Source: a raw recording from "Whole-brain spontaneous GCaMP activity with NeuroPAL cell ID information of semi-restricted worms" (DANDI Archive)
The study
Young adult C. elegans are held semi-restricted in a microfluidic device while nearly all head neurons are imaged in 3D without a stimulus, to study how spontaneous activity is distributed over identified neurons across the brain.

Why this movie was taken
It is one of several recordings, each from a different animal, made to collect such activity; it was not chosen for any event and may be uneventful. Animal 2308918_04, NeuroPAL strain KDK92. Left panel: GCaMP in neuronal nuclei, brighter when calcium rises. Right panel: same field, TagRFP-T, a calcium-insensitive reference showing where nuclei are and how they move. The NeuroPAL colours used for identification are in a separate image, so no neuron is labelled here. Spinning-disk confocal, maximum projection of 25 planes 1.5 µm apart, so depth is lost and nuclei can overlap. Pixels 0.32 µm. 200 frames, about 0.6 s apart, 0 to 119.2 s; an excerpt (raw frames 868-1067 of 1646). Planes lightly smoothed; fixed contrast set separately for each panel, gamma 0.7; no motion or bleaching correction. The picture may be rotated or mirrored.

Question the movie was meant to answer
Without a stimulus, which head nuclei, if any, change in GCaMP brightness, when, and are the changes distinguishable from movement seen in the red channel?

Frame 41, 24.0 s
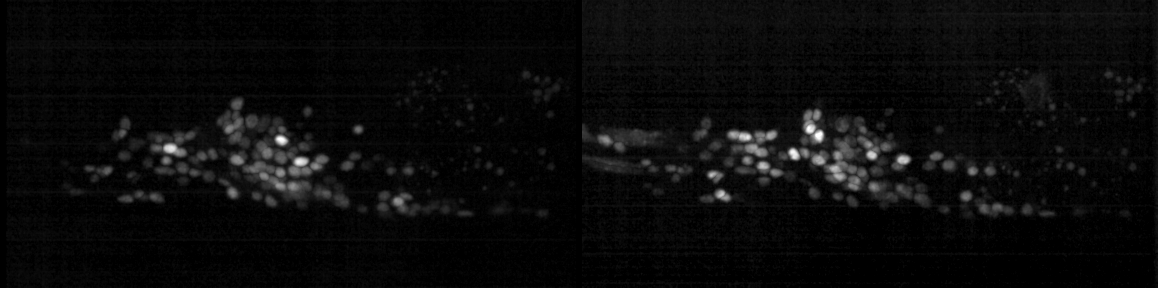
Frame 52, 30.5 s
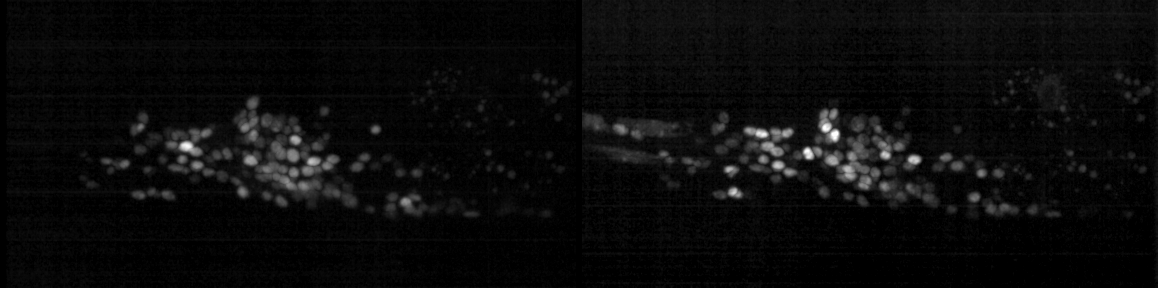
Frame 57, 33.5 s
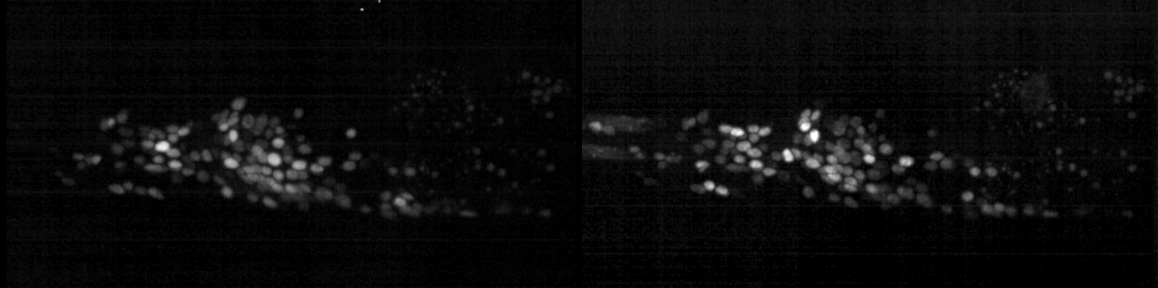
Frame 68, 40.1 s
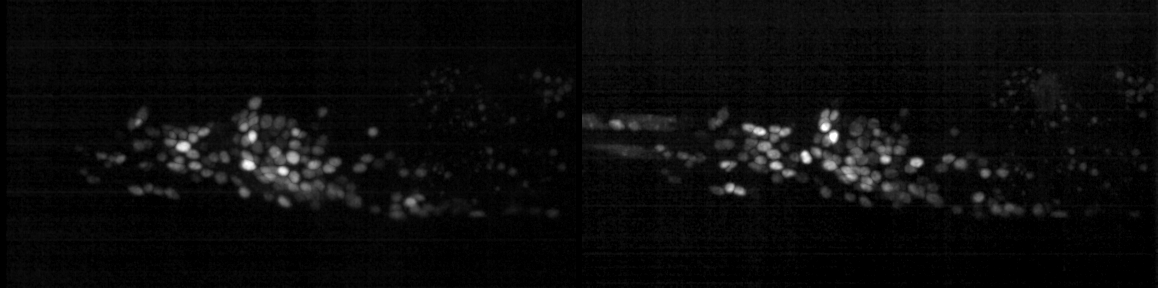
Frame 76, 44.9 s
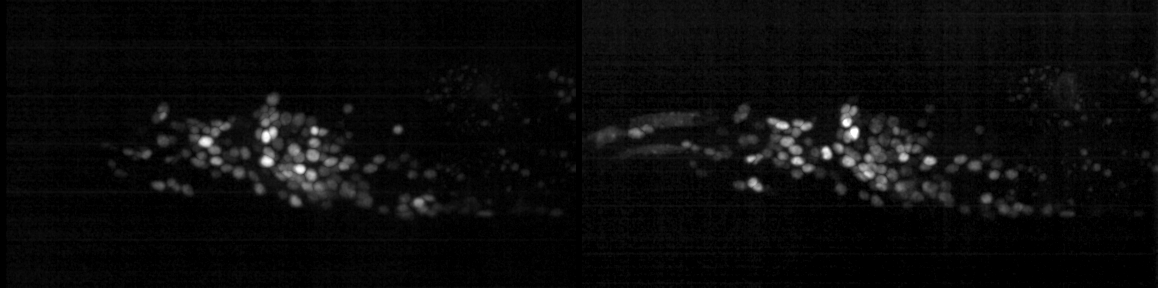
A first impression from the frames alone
One neuron brightens during held forward positions and peaks near the start of retraction. Notes place peaks near 17, 62, 70-71, 106 and 116 s, with steady TagRFP-T, and the close-ups show it relatively bright at 16.8, 105.4 and 115.6 s. Several of these follow a forward hold; no peak is reported at other forward turns such as 28, 38, 52 or 89 s. This suggests dependence on hold duration or stretch rather than on every reversal. Inference: stretch sensing, a retraction command, or a head motor neuron. It was picked after the fact from many nuclei.

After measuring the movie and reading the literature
One ventral neuron brightens as the head extends
In one worm, a ventral head neuron slowly brightened during forward extension of the head and dimmed afterwards in all 7 extension periods measured, but this was not seen in five other worms and its cause is untested.

What was seen comes from one nucleus in one worm, and five other worms did not show it. The tests that would give a cause could not be run: naming the cell, imposing stretch without movement, silencing it, and aligning the full 1,646-frame recording.

The first reader reported a ventral neuron brightening during forward holds and peaking near retraction. The brightening is real. After movement was removed with the red channel, all five reported peaks are found, at 16.8, 61.7, 70.1, 106.0 and 116.2 s. GCaMP doubles while TagRFP-T varies by 4% and the surround is almost dark.

The retraction part fails. Over 14 onsets the peak-at-onset index is no better than shifted data (p 0.27, rank 21 of 73), and only 5 of 14 onsets follow a clear rise. Hold duration is not a significant predictor. What the signal follows is posture over the last several seconds: it falls after 7 of 7 extension periods and rises by more than 5% in 4 of 7. A leaky average of neck extension gives r 0.82, and its time constant transfers between halves of the movie (0.82 and 0.78). After correction for 73 nuclei and six time constants, p is 0.006 by circular shift but 0.046 with phase-randomised extension, so chance is not comfortably excluded.

Stretch is not established. Neck angle fits equally well (r -0.83), while the length of the anterior head hardly fits (at most 0.34). Extension, neck bend and forward drive move together here. The posterior neighbour shares the time course (r 0.82), but its red signal varies with extension (-0.55), so I count it as suggestive only. Four of 33 red-clean nuclei are anti-phase, which fits known opposed command states that persist without movement (Kaplan et al., a check, the nearest paper opened). Left as new is only the slow extension relation in an unnamed cell.

Could processing produce it? Projection hides depth, and it clearly disturbs other nuclei (80, 66, 31). For nucleus 12 the isolated position and steady red argue against this, but a tilt of the neck could alter the projected extension itself. The 119 s excerpt holds about five cycles, which inflates correlations; movie 4 reached r 0.87 with a nearly still animal. Display contrast and gamma were inverted before measuring.

Replication: 0 of 5 movies, with homologues guessed by layout; a failure to replicate, not a disproof.

The likeliest account is ordinary: forward-state or posture-linked activity in a ventral head motor neuron.

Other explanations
Neck-bend signal (motor or proprioceptive), about 17%. For: the main-to-posterior angle fits equally well (leaky r -0.83 at 8 s), so extension and neck angle are not separable here; RME and SMD bend signals are in print. Against: bend of the anterior head does not fit (r -0.08, p 0.90; leaky at most -0.22).
Axial stretch sensing, about 12%. For: follows main-to-posterior distance. Against: anterior-to-main distance does not fit; forward drive, neck angle and stretch vary together; RME activity persists in immobilised worms.
Chance agreement of slow signals, about 11%. For: about 5 peaks, one animal, nucleus and model chosen after the fact, familywise p 0.046 in the stricter null, high r from drift in movie 4, 0 of 5 replicates. Against: split-half transfer 0.82 and 0.78.
Movement, focus or projection artefact, about 5%. For: nuclei 80, 66 and 31 show it (red r -0.82 to -0.88 with extension), and 35 partly does (-0.55). Against, for nucleus 12: red CV 4%, dark surround.
Retraction command, about 3%: not locked to onset (p 0.27), 5 of 14 onsets preceded by a rise.
Hold-duration timer, about 2%: not significant; a leaky response would mimic it.

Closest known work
Nearest: PMC7014571 (Kaplan et al. 2020, passages opened). Same - slow forward/reverse command states, opposed populations, RMEV and SMDV co-active. Differs - identified neurons, immobilised or freely moving worms; the passages read show no leaky relation to head extension. Left as new: only this temporal relation in one unnamed nucleus of one semi-restricted worm.
PMC4854516 (Shen et al. 2016, passages opened). Same - ventral RMEV active with head movement, also in immobilised worms. Differs - locked to head bending.
PMC13661047 (passages opened). Same - RME cluster associated with forward, anti-correlated with AVA, in a microfluidic chip. Differs - paralysed and stimulated animals.
PMC6010301 (Yeon et al. 2018, passages opened). Same - SMDD sense head-muscle stretch. Differs - dorsal bending, not axial extension.
PMC8439659 and PMC5120884 (not opened; abstracts seen): velocity and curvature tuning in moving worms; RID activity rises in forward movement.
Atanas et al. 2023: recalled, not found or opened, a lead only.

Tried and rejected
Retraction-onset locking (p 0.27, rank 21/73). Hold duration (not significant). Anterior head bend (r -0.08) and anterior-to-main distance (r 0.00). Instantaneous extension (r 0.46) is weaker than leaky (0.82). Backward displacement (r -0.55 unlagged) transfers less well between halves (0.79 then 0.53). Nuclei 80, 66 and 31 rejected and 35 downgraded because their red varies with extension. Layout-matched homologues: 0 of 5 movies. My first draft called the signal independent of bending; a check showed that neck angle fits equally well, so this is withdrawn, as is the claim of two equally secure neurons. First flow run did not finish; repeated on a cropped field.

